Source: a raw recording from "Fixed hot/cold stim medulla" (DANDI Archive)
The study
The authors image live larval zebrafish by two-photon microscopy while the water flowing past them is warmed and cooled, and ask how neurons of the medulla represent hot and cold. Optical planes are recorded one after another, each during its own run of the same temperature sequence.

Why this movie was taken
It is one of many planes (index 1) from fish 89, 7 days post fertilisation, nac -/-; Elavl3-H2B:GCaMP6s. It was not chosen for what it shows. The single grey panel shows nuclear GCaMP6s: each small spot is a neuron's nucleus, brighter when that neuron is active. The plane was aimed at the medulla but may include neighbouring regions; nothing is labelled. There are 171 frames, each a 6.3 s average, over 0-1068 s; pixels are 0.893 µm. Approximate stimulus: 24.6 °C at the start; 18 by 76 s; 25 by 99 s; 31 by 159 s; 34 by 221 s; about 32 until 314 s; about 18 from 409 to 495 s; 25 from 537 to 623 s; 32-33 from 652 to 737 s; 25 by 805 s; 18 from 919 to 969 s; 29 by 1005 s; 25 by 1049 s; 31 at the end. Averaging hides fast events. Contrast is fixed; motion and bleaching are uncorrected; the focal plane can drift; orientation may be rotated or mirrored.

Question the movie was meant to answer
Does the activity of neurons in this plane change with water temperature, and if so, which ones and when?

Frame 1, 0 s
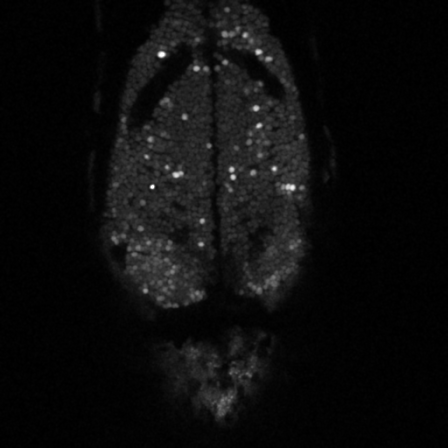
This is the brain of a live 7-day-old larval zebrafish, with nearly every neuron reporting through nuclear GCaMP6s. From other work, trigeminal and somatosensory neurons sense skin temperature through thermosensitive ion channels and drive hindbrain circuits, where some cells follow temperature itself and others its direction or rate of change. These signals help steer swimming away from harmful heat or cold. The coming cooling and warming will test whether neurons here prefer cold, heat or change. A response that returns with the repeated temperatures would be the strongest evidence.

Two halves packed with neuronal nuclei flank a dark midline, which is probably ventricle or a cell-free seam. Oblique dark gaps could be fibre-rich neuropil or ventricle, and the hazier tissue beyond the paired lobes is probably a separate region grazing the focal plane. I cannot assign regions confidently.

At about 24.6 °C, most neurons carry only dim calcium signal, while a few dozen scattered nuclei, some in pairs or small clusters, stand out, as expected if activity is sparse at baseline. The paired lobes contain a denser population of moderately bright nuclei. A single frame cannot separate ongoing firing from strong reporter expression, so these bright cells are not yet thermosensitive candidates; nuclear calcium also lags firing by seconds.

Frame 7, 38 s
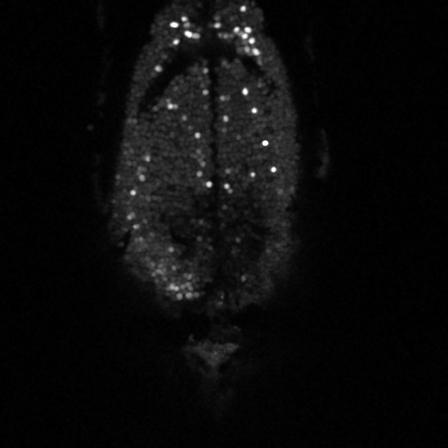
Most of the change in the first 20 s comes from the brain shifting through the focal plane, so a different set of neurons is now being sampled. Between 0 and about 13 s the hazy tissue beyond the paired lobes shrinks to a small wedge, one lobe loses most of its bright nuclei, and the oblique gaps join across the midline into one dark band, probably a boundary of neuropil or ventricle. Many cells bright at 0 s therefore left the plane rather than fell silent, and should not serve as the baseline.

Once the view steadies, several neurons beside the midline brighten between about 25 and 38 s, on both sides, while strong cells farther out stay bright. As the water is cooling, they could be cold- or cooling-responsive, but spontaneous activity or slow residual drift fits too. The cluster beyond the dark band has been bright since 6 s and is probably newly in focus, so it cannot yet be tied to temperature.

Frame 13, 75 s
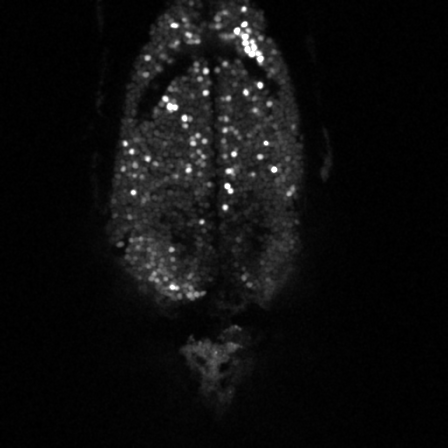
Neurons in this plane become more active as the water nears 18 °C, with at least two time courses. Small columns of neurons on both sides of the midline brighten together at about 44 s and partly fade by 57 s. A wider set, including the outer part of one half, then lights up at 75 s. Such abrupt, shared pulses suggest a common input, perhaps swim or arousal signals triggered by cooling, though behaviour is not shown.

The cluster beyond the dark band on one side instead climbs steadily from about 50 s to saturation, while its counterpart across the midline dims. A pair of cells beside the oblique gap in the opposite half brightens by 57 s and stays bright. These sustained cells are better candidates for following cold, and the cluster's climb is no longer explained by coming into focus alone. The lopsidedness may reflect a tilted plane. Tissue beyond the lobes' far end also enlarges, so some drift continues; rewarming should show whether these cells fall silent.

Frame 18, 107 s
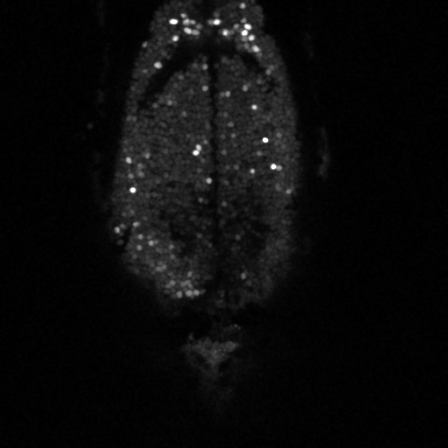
Rewarming silences much of the cold-evoked population. The saturated cluster beyond the dark band and the group beside the opposite oblique gap are still bright at 82 s, weaken at 88 s and are dim by 94 s, as the water nears 25 °C. The hazy tissue barely changes between 88 and 94 s and their nuclei remain faintly visible in place, so firing probably fell rather than the cells leaving the plane. Nuclear calcium clears slowly, so their drive probably stopped early in the rise. This strengthens the case for a cold response, though one cycle cannot exclude a response to cooling rate or an arousal bout.

Not every cell follows: a few neurons beside the midline in one half are brightest at about 94–101 s, so their drive outlasts that of the cluster or follows the rewarming.

At 101–107 s neurons beyond the dark band brighten on both sides, including the counterpart that dimmed in the cold. The hazy tissue is already shrinking at 101 s and has lost about two thirds of its area by 107 s, so new cells are entering the plane as others leave, and this brightening cannot be credited to warming.

A few lateral cells stay bright throughout, apparently regardless of temperature.

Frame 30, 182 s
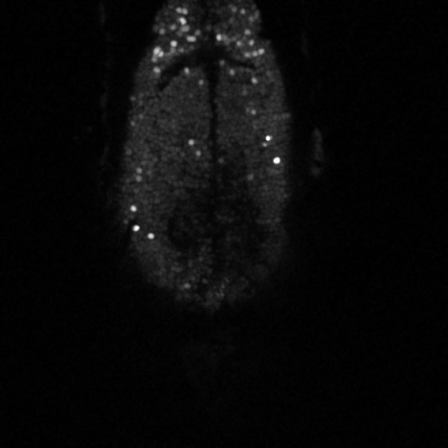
Near 30 °C, many hindbrain neurons on both sides of the midline fire in one brief surge. At 170 s, roughly a hundred nuclei light up across the middle of both halves, including a transverse row ending at the midline, and by 176–182 s nearly all are dim. The plane shifts just before 170 s but looks the same at 170 and 176 s, so at least the switching off is a real fall in activity. The water had peaked near 31 °C about 10 s earlier and was slowly cooling. So short a burst during a slow change is unlikely to encode temperature itself; a swim or arousal signal, perhaps provoked by the recent heat, is more plausible, though spontaneous recruitment is possible.

Beyond the dark band, a compact row reaching across the midline is strongest at 113–132 s, near 24 °C, and clearly dimmer at 176–182 s in a matching view at about 29 °C, so it does not follow warmth and may be suppressed by it. From 157 s a broader, more lateral set glows on one side and outlasts the surge, a tentative warming candidate because a shift also exposes more of this tissue.

The focal plane moves back and forth: the far-end cells of one half brighten at 144 s as the hazy tissue returns, so they are weak evidence.

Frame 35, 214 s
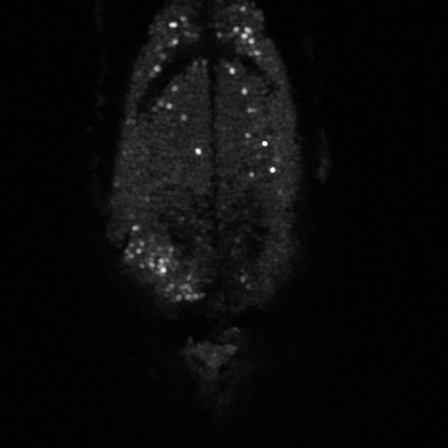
The water has dipped to about 28 °C and is climbing to its 34 °C peak, but no second population-wide surge appears. This supports reading the 170 s burst as a passing bout rather than a code for temperature itself. Neurons beyond the dark band remain active on both sides of the midline, strongest at about 201 s. One beside the midline climbs from 188 to 201 s, then fades by 214 s.

The focal plane shifts between 195 and 207 s: the hazy tissue returns and the oblique gaps lengthen. The lateral bright cells change at the same time, as do the cells beyond the band, so dimming there need not mean silencing. Dozens of neurons at the far end of one half also appear. They showed up with the same tissue at 144 s, and probably at 0 s in cooler water, so depth explains much of this. Some brighten further from 207 to 214 s while the hazy tissue is still growing. However, more of them are bright at 214 s than in the closely matching view at 151 s, so real activity probably adds to the shift.

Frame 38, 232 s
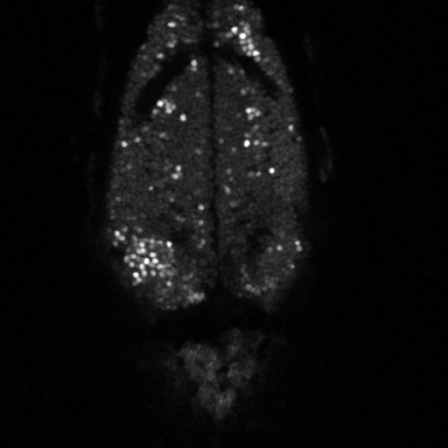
Around and just after the 34 °C peak, neurons are recruited on both sides of the midline, but the brain is also moving through the focal plane. Beside the oblique gap in one half, two cells brighten by 220 s and a compact group is active by 232 s; a similar group appears at a roughly matching position across the midline. Beyond the dark band, a strip of neurons on one side is mostly dim at 220 s and near saturation by 232–245 s. This strip is the cluster that saturated during the first cooling: nearly every cell in it brightens again here, in a similar view. It therefore answers strong heat as well as cold, which rules out simple cold preference and fits a signal of thermal challenge, or heat-triggered arousal.

The far-end population gains dozens of bright nuclei, though the hazy tissue enlarges with it and nuclei smear at 226 s, probably from movement. A few of its cells already intensify at 220 s, so activity likely contributes. Many of the other newly bright nuclei are dimmer again by 245 s, as expected of a brief bout. One neuron near the midline fades from 214 to 220 s, while a lateral cell stays bright, so activity is not rising uniformly.

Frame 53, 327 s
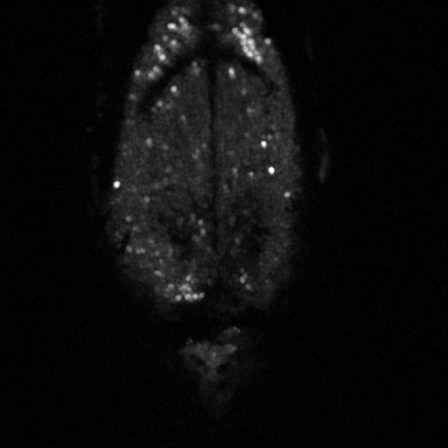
Heat-recruited neurons separate into brief and lasting responders while the water holds near 32 °C. Beyond the dark band, the near-saturated cluster stays active through 314 s, and cells across the midline gain strength by 251–276 s. The view jitters between neighbouring averages here, but the cluster's cells stay bright through the jitter. Because the same cells saturated in the first cold, they are better described as responding to both extremes than as warmth detectors; lasting arousal could also hold them on.

The group beside the oblique gap weakens after 251 s but keeps a few active cells. The far-end population also declines: many nuclei remain visible but dim between 264 and 276 s, two averages with similar amounts of hazy tissue, so firing probably fell. This could be adaptation or the slight drop from the 34 °C peak; a few of its cells recover by 314 s. At about 308 s, neurons beside the midline brighten on both sides for roughly one average, probably a small bout, although jitter may exaggerate it.

Between 314 and 327 s, as cooling begins, the plane shifts: the hazy tissue shrinks, and nuclei are smeared at 327 s, probably by movement. The far-end dimming then, and the newly bright cells beyond the band, cannot be assigned to cooling.

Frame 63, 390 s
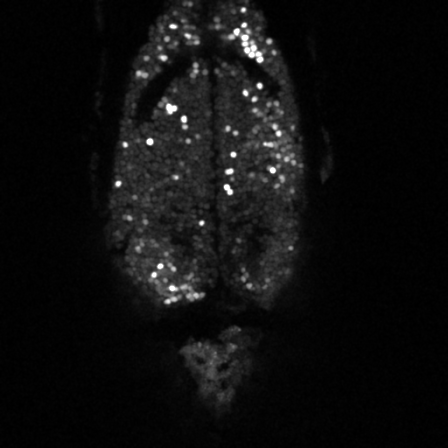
Cooling from the heat brings a brief surge, then a staged recruitment that builds as the water approaches 18 °C. At 333 s, near 29 °C, about 80 nuclei brighten together on both sides of the midline, laterally and beyond the dark band; most are dim by 339 s although the hazy tissue barely changes. It follows the smeared average at 327 s, so a swim or struggle bout, perhaps provoked by the falling temperature, is likely.

The slower recruitment is the best evidence so far for cold-related activity. Beside the oblique gap in one half, a few cells strengthen from about 358 s and form a bright group by 390 s. Neurons near the midline in the other half, nearly silent in the heat, build gradually and stay bright. Dozens of that half's lateral neurons then appear abruptly at 390 s, near 20 °C, resembling the late lateral recruitment at 75 s. The gradual cells may follow falling temperature, whereas the late group may need a cold threshold or an arousal signal.

Beyond the dark band, the cluster that was active in the heat never falls silent and intensifies to saturation, while several cells across the midline fade after 371 s and could prefer warmth. The gaps widen and the hazy tissue enlarges, so slow drift contributes, but the lateral group's sudden onset within a nearly stable view favours real activity.

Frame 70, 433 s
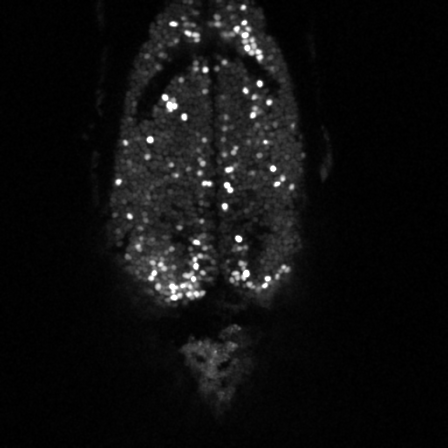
Holding the water near 18 °C separates brief from lasting cold responses. The lateral neurons that appeared at 390 s fade by 396–402 s and are mostly dim by 415 s, so they do not simply report cold; onset of cold, adaptation or an arousal bout fits better. The group beside the oblique gap and the bright cluster beyond the dark band persist. For both this is a second response to cold, although the cluster, and part of the gap group, were also active in the heat.

The far-end population is recruited on both sides, growing from a few cells at 402 s to a rim of active nuclei by 415 s that remains bright. The hazy tissue barely changes, so this is rising activity. Most of these rim neurons were dim in the heat, when a different, more lateral far-end group was active in one half, so they are candidates for prolonged cold rather than for heat and cold alike. Delayed arousal or spontaneous activity remains possible.

Near the midline, one cell strengthens from 415 to 421 s and a pair across from it between 421 and 433 s, so recruitment is staggered.

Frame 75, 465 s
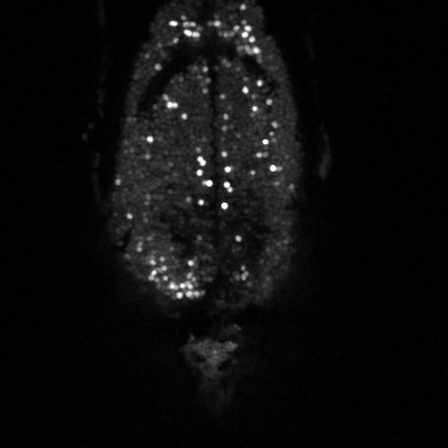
Although the water stays near 18 °C, the cold-evoked population is turning over. The far-end neurons fade unequally: one half's outer rim dims from about 446 s and is almost gone by 459 s, while the other half keeps many bright nuclei. Unequal fading fits a decaying bout or adaptation, but the hazy tissue shrinks by about half over this period, so slow or tilted drift may remove some cells.

The group beside the oblique gap weakens from about 446 s, and the cluster beyond the dark band more clearly after 452 s. They outlast the lateral neurons but do not hold a constant level at constant temperature, so they probably adapt slowly, unless drift explains the decline.

Near the midline, several neurons in one half instead strengthen between 440 and 452 s and stay bright, facing cells already active across the midline. This staggered gain argues against uniform bleaching and could reflect delayed cold recruitment or spontaneous activity.

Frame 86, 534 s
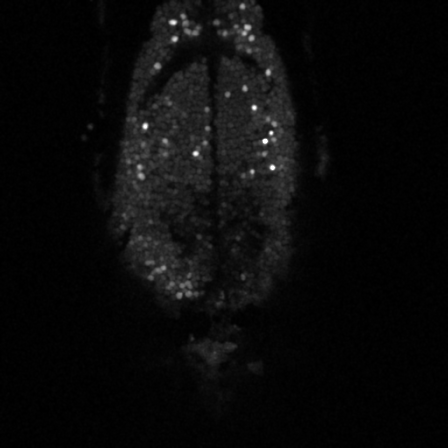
Rewarming switches off the cold-active neurons, most sharply those beside the midline. These cells on both sides stay bright through the rest of the 18 °C hold and until 509 s, are faint but still in place at 521 s, and are almost gone by 534 s. Because nuclear calcium clears slowly, their drive probably ended early in the warming. This shared offset makes delayed cold recruitment likelier than the spontaneous activity suggested at 465 s, although relief from cold-induced arousal could also end it.

The group beside the oblique gap keeps firing until 509 s, then fades, repeating its first rewarming response. Cells beyond the dark band weaken less uniformly, and several remain active. The far-end population also declines after 509 s, so the cold may have helped sustain it.

Several lateral neurons stay bright throughout, arguing against a general loss of signal. New bright cells at 534 s coincide with a shift in the hazy tissue, so they are only tentative warming candidates.

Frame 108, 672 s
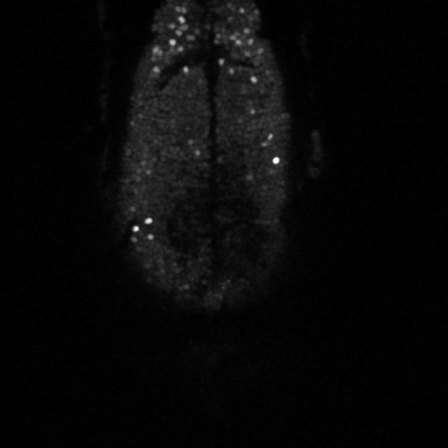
At a steady 25 °C, neurons flanking the midline still fire in a brief surge. Lateral cells brighten in both halves at about 609 s, and at 615 s neurons beside the midline follow on both sides, most strongly as a column in one half. The hazy tissue hardly changes, so refocusing cannot explain it, and with the temperature constant it is best read as a swim or arousal bout. The activity then decays: the column is still bright at 622 s, faint at 628 s and gone by 634 s. The fall begins before heating, so the quiet midline afterwards need not mean that heat suppresses these cells. A smaller group of mainly lateral neurons also flashes at 547 s.

Because the brain alternates between two depths, recognisable by the hazy tissue, I compare only matched views. In the view without this tissue, a row beyond the dark band reaching across the midline is bright at about 578–603 s but dim at 666–672 s, near 33 °C, when a broader, dimmer set is active. The row was also bright near 24 °C and dim near 29 °C earlier, so it seems to prefer mild temperatures or to be suppressed by heat, although fine depth differences could contribute.

Far-end cells mostly come and go with depth, but a small cluster there brightens by 647 s. Near the lobe's outer edge, a group of four stands out at 672 s, only one of which was strong at 578 s: tentative heat candidates. A few lateral cells stay bright across temperatures.

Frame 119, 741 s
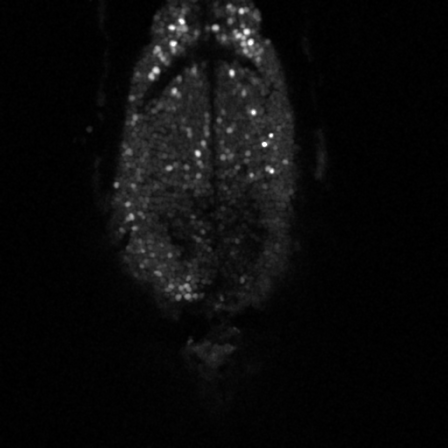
A brief recruitment of many neurons is the main event, and it comes as the heat hold ends. During the steady hold, neurons inside the lobes are mostly quiet, but at 741 s about 20 neurons flanking the midline brighten together on both sides, along with lateral cells and some beyond the dark band. A few had begun to rise at 735 s. The hazy tissue and gaps nearly match those at 729 s, so refocusing cannot explain it. Because the water is only just starting to cool, a response to heat offset is possible, but a spontaneous swim or arousal bout fits as well. Earlier abrupt surges came during slow cooling (170, 333 s) and at a constant 25 °C (615 s), which favours a shared state signal over a temperature code.

Earlier change, from 672 to 704 s, is partly a depth shift as the hazy tissue returns. The far-end cluster appears with it, and three of the four tentative heat candidates disappear; the fourth stays bright until 729 s, then dims at 741 s, so only that cell remains plausible. Several lateral neurons stay bright from 704 s, and neurons beyond the band remain active throughout the heat.

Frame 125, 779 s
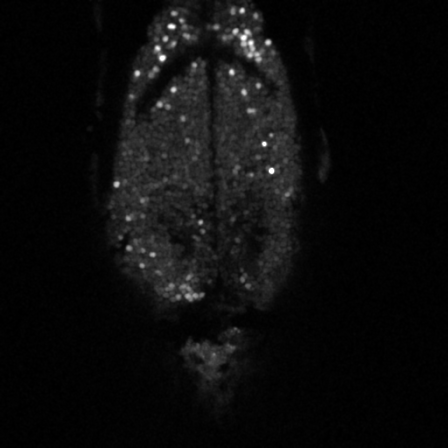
The recruitment seen at 741 s proves brief. Neurons flanking the midline are still bright on both sides at 748 s but mostly faint by 754 s. The hazy tissue has enlarged by 748 s and then barely changes, so the later fading reflects falling activity rather than lost focus. Because the water keeps cooling while these cells fall silent, a swim or arousal bout, or a short heat-offset response, fits better than a temperature code. A few midline cells faintly return at 766 s and are gone by 773 s.

A compact lateral group nearer the far end of one half follows its own course. It appears with the depth shift at 748 s, but several cells then strengthen at 754 s, stay bright to 766 s and dim by 779 s in a matched view. This could be delayed recruitment by cooling or a later part of the bout.

Neurons beyond the dark band and cells beside the oblique gaps stay active, so early cooling from the heat does not switch them off.

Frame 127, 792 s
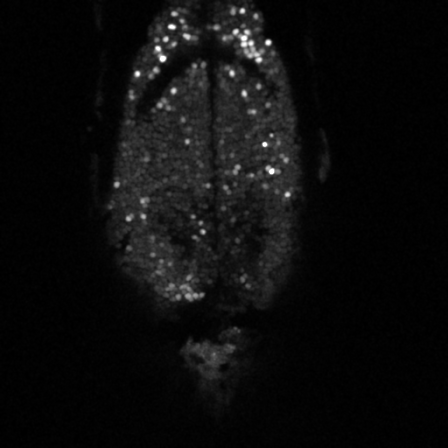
Neurons flanking the midline fire in another brief, bilateral surge, the largest so far. At 785 s, well over a hundred nuclei brighten together in columns along both sides, up to the dark band, along with lateral cells in both halves; by 792 s most are dim again. The hazy tissue and gaps hardly change, so this is activity, not refocusing. The water is cooling from the heat and has reached about 27 °C, much as when a similar surge occurred at 333 s, near 29 °C. Falling temperature may therefore provoke such bouts, although the 615 s surge arose at a constant 25 °C. A shared command or state signal, probably linked to swimming or arousal, fits best, though no behaviour is recorded.

The surge leaves a tail: a few cells near the midline and a lateral group beside a persistently bright neuron stay above their 779 s level, from longer firing or slow calcium clearance. The far-end cells barely change and those beyond the dark band are recruited less, so the drive is selective rather than brain-wide.

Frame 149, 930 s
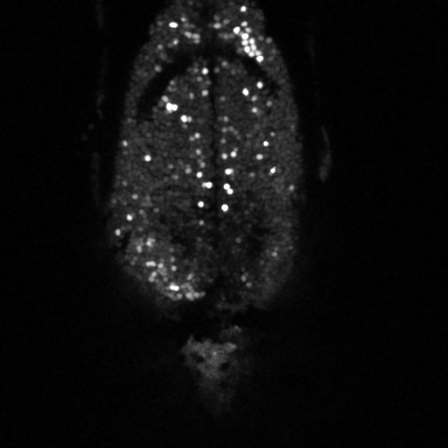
The third cooling again recruits neurons on both sides of the midline, giving the strongest evidence yet for cold-related activity in this plane. A pair beside the midline that was also active in the earlier colds brightens first, but early: it is already strong by about 804–829 s, at 25 °C, well before this cooling. It may respond to the preceding fall from heat, or its threshold may be mild. By 886 s the group beside the oblique gap is active too, and by 905 s paired columns flank the midline. They remain bright at 930 s, unlike the one-frame surges, so sustained cold input fits better than a single bout. Most of them start before the water settles near 18 °C, so the delayed midline recruitment noted at 465 s is not a fixed property; falling temperature or growing cold could drive them.

Beyond the dark band, the cluster weakens to about 836–848 s, then climbs to saturation. Lateral cells opposite fade between 829 and 867 s, but the hazy tissue shrinks by half over the same period while temperature barely changes, so this loss cannot be assigned to cooling. Some cells across from the cluster brighten with it this time. The far-end population grows mainly in one half from 886 s. From about 854 s to 911 s the view is nearly constant, so drift contributes little to the main recruitment, though cold-induced arousal remains possible.

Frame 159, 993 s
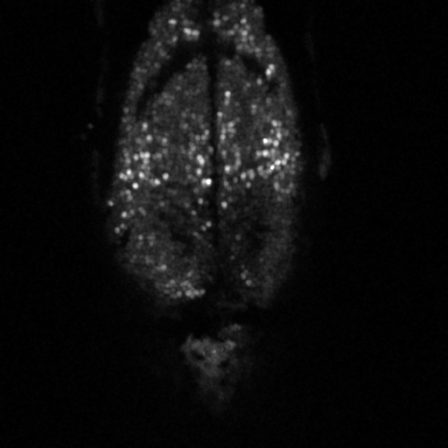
Rapid rewarming coincides with a bilateral surge, after the cold response had already begun to adapt. In a nearly constant view, the upper parts of the midline columns, toward the dark band, fade between 949 and 974 s. The group beside the oblique gap and the cluster beyond the band weaken from about 961 s, much of this before warming began. Several midline neurons farther from the band stay bright to 980 s. The sustained response noted at 930 s is therefore a mix of adapting and persistent cells.

At 993 s, dozens of neurons flanking the midline and in lateral bands of both halves brighten, while the adapting cold groups are nearly lost. Nuclei smear and the gaps change shape while the hazy tissue remains, so the brain probably moved during this average. That fits a swim or struggle bout, perhaps provoked by fast warming, better than a temperature code. Motion also makes the apparent silencing of individual cold cells uncertain.

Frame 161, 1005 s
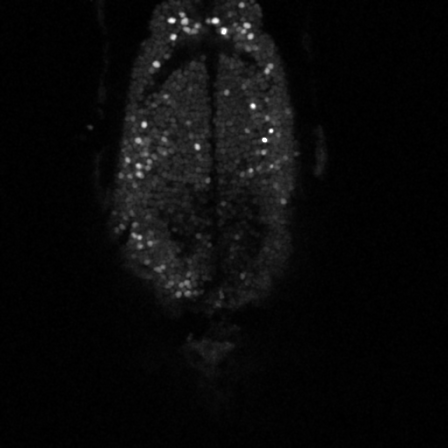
The surge subsides as the water warms toward 29 °C and the brain shifts again. Columns flanking the midline are already dimmer at 999 s, with nuclei sharper again, so their firing probably fell as the brain stopped moving. This supports a brief swim or struggle bout. Lateral bands in both halves stay bright at 999 s, suggesting longer firing or slow calcium clearance. The hazy tissue has shrunk by about 40% at 999 s and is small by 1005 s, so the near-disappearance of the bands by then is not clearly silencing.

Beyond the dark band, several neurons on both sides brighten at 999 s and approach saturation by 1005 s. Their rise accompanies the shift, exactly as during the first rewarming at 101–107 s, when warming and refocusing also coincided. Repetition therefore does not establish a response to warming; different cells entering the plane, release from cold and warming all remain possible.

Inside one lobe, a single neuron also climbs from 999 to 1005 s, a tentative warming candidate. The far-end cluster stays active throughout, so it is not tied to the surge.

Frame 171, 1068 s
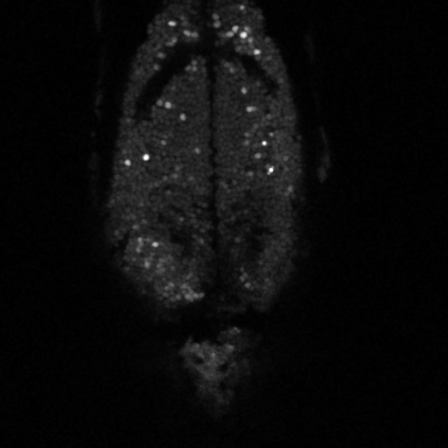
Much of the change here is the brain moving through the focal plane and back: the hazy tissue disappears by 1011–1018 s, returns by 1055 s and is largest at 1068 s. Between the similar views at 1024 and 1037 s, however, neurons in small groups and a short row beside the midline brighten on both sides, and more are bright by 1049 s as the water cools to 25 °C. This fits cooling-related recruitment or a weak arousal bout; their loss by 1055 s coincides with refocusing.

Beyond the dark band, the row reaching across the midline weakens near 29 °C, to about 1030 s, and strengthens strongly by 1049 s as the water returns to 25 °C. It was also bright in similar views near 24–25 °C (113–132, 578–603 s) and dim at 28–33 °C. This repeated pattern fits a preference for mild temperature, or suppression by heat, better than a warmth code, though small depth differences remain within these views.

Comparing matched views at 1005 and 1055 s, the lateral group in one half has faded, while three lateral cells opposite remain bright. The single-cell warming candidate is dimmer but still active, so it remains tentative. The far-end increase at 1068 s, and dimming beyond the band, cannot be assigned to the final warming.

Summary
Skin thermosensory input is known from other work to reach hindbrain circuits that encode temperature, its changes or both. Here nuclear GCaMP6s shows selective neuronal recruitment on top of sparse, ongoing activity. Each cooling recruits neurons (about 44–75, 345–465 and 880–930 s), and rewarming largely ends this activity (88–94, 509–534, 974–1005 s). Cells flanking the midline are the most cold-selective: bright late in the cold holds and nearly silent in the heat. The group beside one oblique gap responds strongly to cold and weakly to heat. The cluster beyond the dark band saturates in each cold but also in the heat hold (232–314 s). Both weaken during cold holds, partly with drift. A far-end rim joins on both sides in the second cold (402–433 s). Brief bilateral surges at 170, 333, 615, 741, 785 and 993 s, several with blurred nuclei, look like swim or arousal bouts. Focal shifts, especially early, at 320 s, near 540 s and after 999 s, limit cell-by-cell tracking.

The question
Yes, in part: activity changes with temperature, and cold gives the convincing evidence, because recruitment returns in all three coolings. Neurons flanking the midline are bright at 465 s, silent by 534 s, mostly quiet at 779 s and recruited again by 905–930 s; one pair starts earlier, at 25 °C. Three other planes of this fish, run separately, also become most active around 18 °C in every cooling; in a deeper one, bright nuclei roughly triple from the start to each cold period, then decline within the holds. The cluster beyond the band is not a cold detector, since the same cells are active near 32 °C. Brightening beyond the band during rewarming (101–107, 999–1005 s) coincides with focal shifts and establishes no warming cells. No neuron is established as a heat detector. Drift, unrecorded behaviour and unlabelled anatomy prevent firm assignment of tuning or region; 1068 s does not test the final warming.

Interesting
1. About 50 to 140 neurons on both sides brighten together for one or two averages at 170, 333, 615, 741, 785 and 993 s. Separate runs of other planes surge at similar stages: all three at 992–998 s during fast rewarming, two at 333–345 s and one at 785–791 s while cooling from heat. Temperature change therefore probably provokes swim or struggle bouts, although the 615 s surge came at constant 25 °C. I am confident in the surges, moderately in this cause. Faster imaging with tail or motor-nerve recording would test it.

2. Nearly every cell of the cluster beyond the band is active in both cold and prolonged heat, and weaker at 25 °C in similar views. It might signal departure from a comfortable temperature, or arousal. Confidence is moderate. By contrast, the far-end neurons active in heat (232 s) and cold (433 s) are mostly different cells. Randomised hot, cold and non-thermal stimuli with motion-corrected volumes would separate these.

3. A row beyond the band, seen only in the view without hazy tissue, is bright near 24–25 °C (113–132, 578–603, 1049 s) and dim at 28–33 °C (176–201, 666–697 s). It could be suppressed by heat. Confidence is low to moderate because depth varies within these views and none was recorded in the cold. A stabilised plane with stepped temperatures would test it.

